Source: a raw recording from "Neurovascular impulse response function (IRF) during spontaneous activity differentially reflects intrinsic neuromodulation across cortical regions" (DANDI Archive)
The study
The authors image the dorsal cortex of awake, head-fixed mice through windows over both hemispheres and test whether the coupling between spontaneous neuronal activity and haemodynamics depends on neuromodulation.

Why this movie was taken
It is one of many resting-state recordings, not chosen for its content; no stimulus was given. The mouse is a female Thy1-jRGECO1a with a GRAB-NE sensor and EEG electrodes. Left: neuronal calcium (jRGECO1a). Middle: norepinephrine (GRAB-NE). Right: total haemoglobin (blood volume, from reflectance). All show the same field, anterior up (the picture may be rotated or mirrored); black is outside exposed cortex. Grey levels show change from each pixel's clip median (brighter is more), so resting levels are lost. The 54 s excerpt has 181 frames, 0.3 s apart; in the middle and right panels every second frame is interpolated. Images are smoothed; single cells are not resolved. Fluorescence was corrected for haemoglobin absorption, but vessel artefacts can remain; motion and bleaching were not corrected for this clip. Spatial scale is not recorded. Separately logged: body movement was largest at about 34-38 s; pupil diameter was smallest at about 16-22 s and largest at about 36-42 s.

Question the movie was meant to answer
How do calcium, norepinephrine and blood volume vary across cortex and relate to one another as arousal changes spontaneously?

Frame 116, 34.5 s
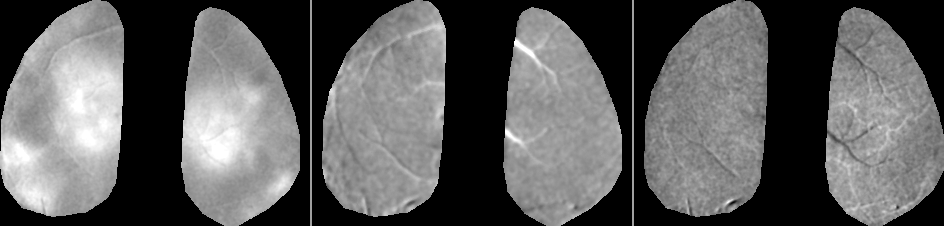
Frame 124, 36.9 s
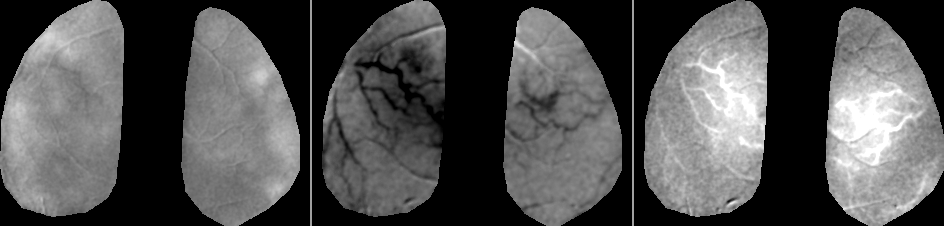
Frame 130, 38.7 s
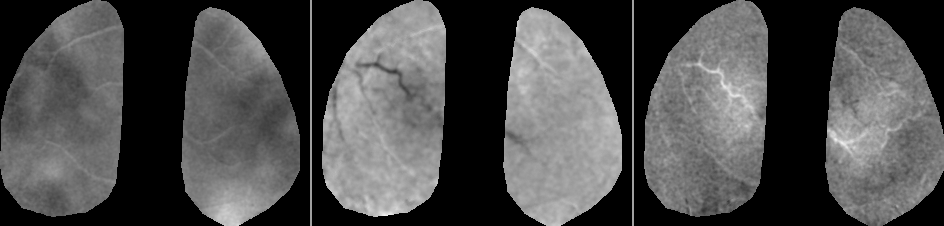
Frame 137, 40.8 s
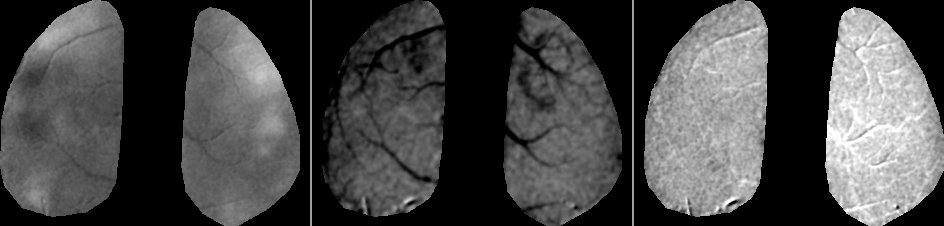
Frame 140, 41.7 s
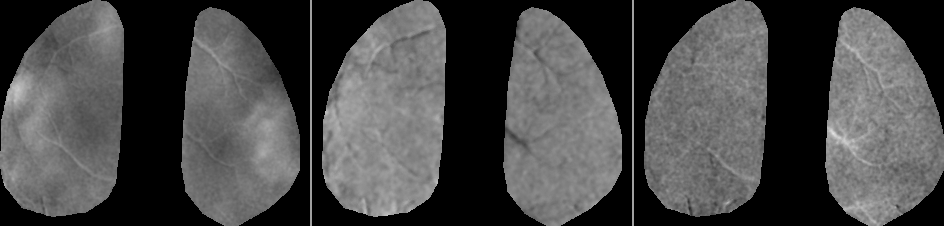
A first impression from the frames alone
Two vessel sets change separately: tortuous branches fill with the movement burst, smooth trunks later in the whole-field surge. Seen: at 35.4 s the tortuous central branches turn dark in GRAB-NE and fill in blood volume. The smooth frontal and medial trunks of the right-hand hemisphere stay bright in GRAB-NE from 33.9 to 35.4 s. At 40.8 s the pattern differs: smooth trunks, including the left-hand transverse anterior vessel and posterior diagonal vessel, turn strongly dark while most of the tortuous central tree is no longer prominent. Inference: the tortuous set is probably arterial and the smooth set venous. If so, 36.9 s is active arteriolar dilation and 40.8 s is venous congestion, for example from raised abdominal or thoracic pressure. The notes called the 40.8 s event a pressure surge but did not use vessel identity. Separating the sets could split neuronal from systemic blood volume, and show which one drives the apparent GRAB-NE collapse.

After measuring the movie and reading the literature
Artery-like and vein-like vessels change at different times
In one movement bout, winding artery-like vessels on the mouse brain surface filled with blood, and smooth vein-like trunks darkened a few seconds later in two fluorescence channels, but blood volume in those trunks did not measurably rise at that moment, so the proposed venous congestion is not shown.

The first reader's picture is right for this one event, its cause is not shown, and most of it is known physiology. Around the movement at 34-38 s, all five traced winding branches gained blood volume, by up to 0.75 uM, while GRAB over them fell by up to 1.8%. The profile is one-sided, so displacement does not explain it, and the volume follows mean calcium by about 0.6 s. This fits dilating pial arteries; the identity is inferred.

All four smooth trunks then darkened at 40.2-40.8 s, the two lowest GRAB samples of 91, with no circular shift of 90 as extreme. The faster calcium channel shows the same dip. Their earlier brightening is weak once displacement is integrated out: 0.9 SD over the whole window.

Venous congestion is not supported. Trunk blood volume at 40.2-40.8 s was unchanged, with 80 of 90 shifts as extreme, and the trunk-versus-branch difference in blood volume was not significant (12 of 90). The trunks darkened one sample before the whole-field surge, and a larger field drop occurs at 45.6 s. Against this reading, trunk volume was slightly high at 37.8-39.0 and 41.4 s, and HbT may be insensitive in thick veins.

Other movies support the arterial half better than the venous half. Branches filled with movement in all four measured movies with a large bout. Late trunk darkening was significant in 775 (0 of 90), but on paths chosen from those frames, without calcium confirmation, and with a trunk HbT rise (2 of 90). In the mutant-sensor movie it was not significant (13 of 90), with three trunk-dark onsets unrelated to movement. That control therefore cannot exclude norepinephrine; the calcium dip in the main clip argues against it. Branch GRAB darkening did not recur in 722 or 775, so the sign of the fluorescence residual varies between animals.

The excerpt itself can contribute: median subtraction hides vessel type, every sixth frame can alias breathing and pulse, and trunk pixels clip at 40.8 s. HbO and HbR apart, flow direction, breathing and abdominal EMG are absent, so cause and vessel class are untested.

The nearest paper opened, PMC11931294, reports fast arterial filling, early blood loss in draining veins and a later rise above baseline over 2343 locomotion events; PMC12119086 covers haemodynamic occlusion of green fluorescence. The source paper was not found. What is left is a caution from one clear case: vein pixels may carry a late drop in corrected fluorescence that total haemoglobin does not show at that moment.

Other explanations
1. Image displacement only. FOR: trunk profiles are strongly antisymmetric and the first SVD component looks like vessel edges. AGAINST: tortuous profiles are symmetric; late trunk darkening survives integration in two channels. Sole cause 5%; major contaminant of trunk HbT and early trunk brightening 90%.
2. Haemoglobin-correction residual at vessels. FOR: tortuous GRAB and HbT r -0.85 in main. AGAINST a fixed-sign residual: tortuous GRAB brightens in 722 (+2.2 SD) and is flat in 775 (0.0 SD) while HbT rises in both. It carries the signal but does not explain different timing. 80% for trunk GRAB.
3. Norepinephrine-related contrast at trunks. AGAINST: the calcium channel shows the same dip in main (4 of 4). FOR: the mutant movie does not show significant late darkening, and calcium does not confirm it in 775, so the control does not exclude it. 10%.
4. Breathing or pulse aliased by taking every 6th of 10 Hz frames. FOR: field GRAB and HbT swing oppositely in all three clips of this mouse (r -0.68, -0.69, -0.77). AGAINST: calcium resolves the trunk dip over about 5 samples. 40% for the field surge, 15% for the trunk dip.
5. Unrelated to movement. FOR: trunk-dark onsets without movement in the preceding 10 s, main 1.2 s (history before the clip unknown) and three of four in 722. AGAINST: 8 of 12 onsets over five movies follow a bout, but bouts are frequent, so this is weak. 30%.
6. Both sets the same class. AGAINST: GRAB time courses differ (0 of 90). 5%.

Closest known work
Nearest opened: PMC11931294. Over 2343 locomotion events, large midline draining veins lose HbT early, before the HbT rise in whisker-region artery and vein; the artery rises most and fastest; draining veins later exceed baseline. Same: two vessel classes with different timing around movement, fast arterial filling. Differs: theirs is measured in HbT; the main clip's split is in fluorescence, with no significant trunk HbT change. Left as new: only a brief late trunk dip in GRAB and calcium after a bout, one clear case.
PMC6893036 (opened): respiration modulates cerebral oxygenation in locomotion; oxygenation rises in artery, vein and parenchyma. No fluorescence split.
PMC12119086 (opened): haemodynamic occlusion gives GFP responses of GRAB-like size, correlated with vessel dilation. Same artefact class, no artery/vein timing in the passages read.
Huo et al. 2015 (PMC4555186; title seen in reference lists; could not be opened): venous blood volume rise in locomotion attributed to cardiovascular changes.
PMC4181491 (not opened; abstract opening): most dural vessels constricted during locomotion.

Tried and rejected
Single-pixel trunk contrast: dominated by displacement, replaced by integrated profiles. First crop had a 10 px calcium offset, fixed in a check. SVD to define the sets: mixes motion and both sets.

AGAINST MY READING: HbT dissociation in main not significant (12 of 90); early trunk brightening 0.9 SD over the full window; late trunk darkening not significant in 722 (13 of 90), as is its GRAB dissociation (21 of 90); no calcium confirmation in 775; trunk HbT rises late in 775 (2 of 90); tortuous GRAB does not darken in 722 or 775; trunk-dark onsets without movement in 722 and at 1.2 s in main; trunk and field HbT uncorrelated across the main clip (0.00).

PROCESSING: each pixel's clip median is subtracted, so resting absorption and vessel type are lost and vessel motion appears as edge pairs. Interpolated frames were excluded. Taking every 6th frame can alias breathing and pulse. Display clipping affects trunk pixels at 36.0 and 40.8 s, and would shrink the late dip at 40.8 s. No depth projection or time averaging was stated. The 54 s excerpt holds one large bout and may miss events before 0 s.

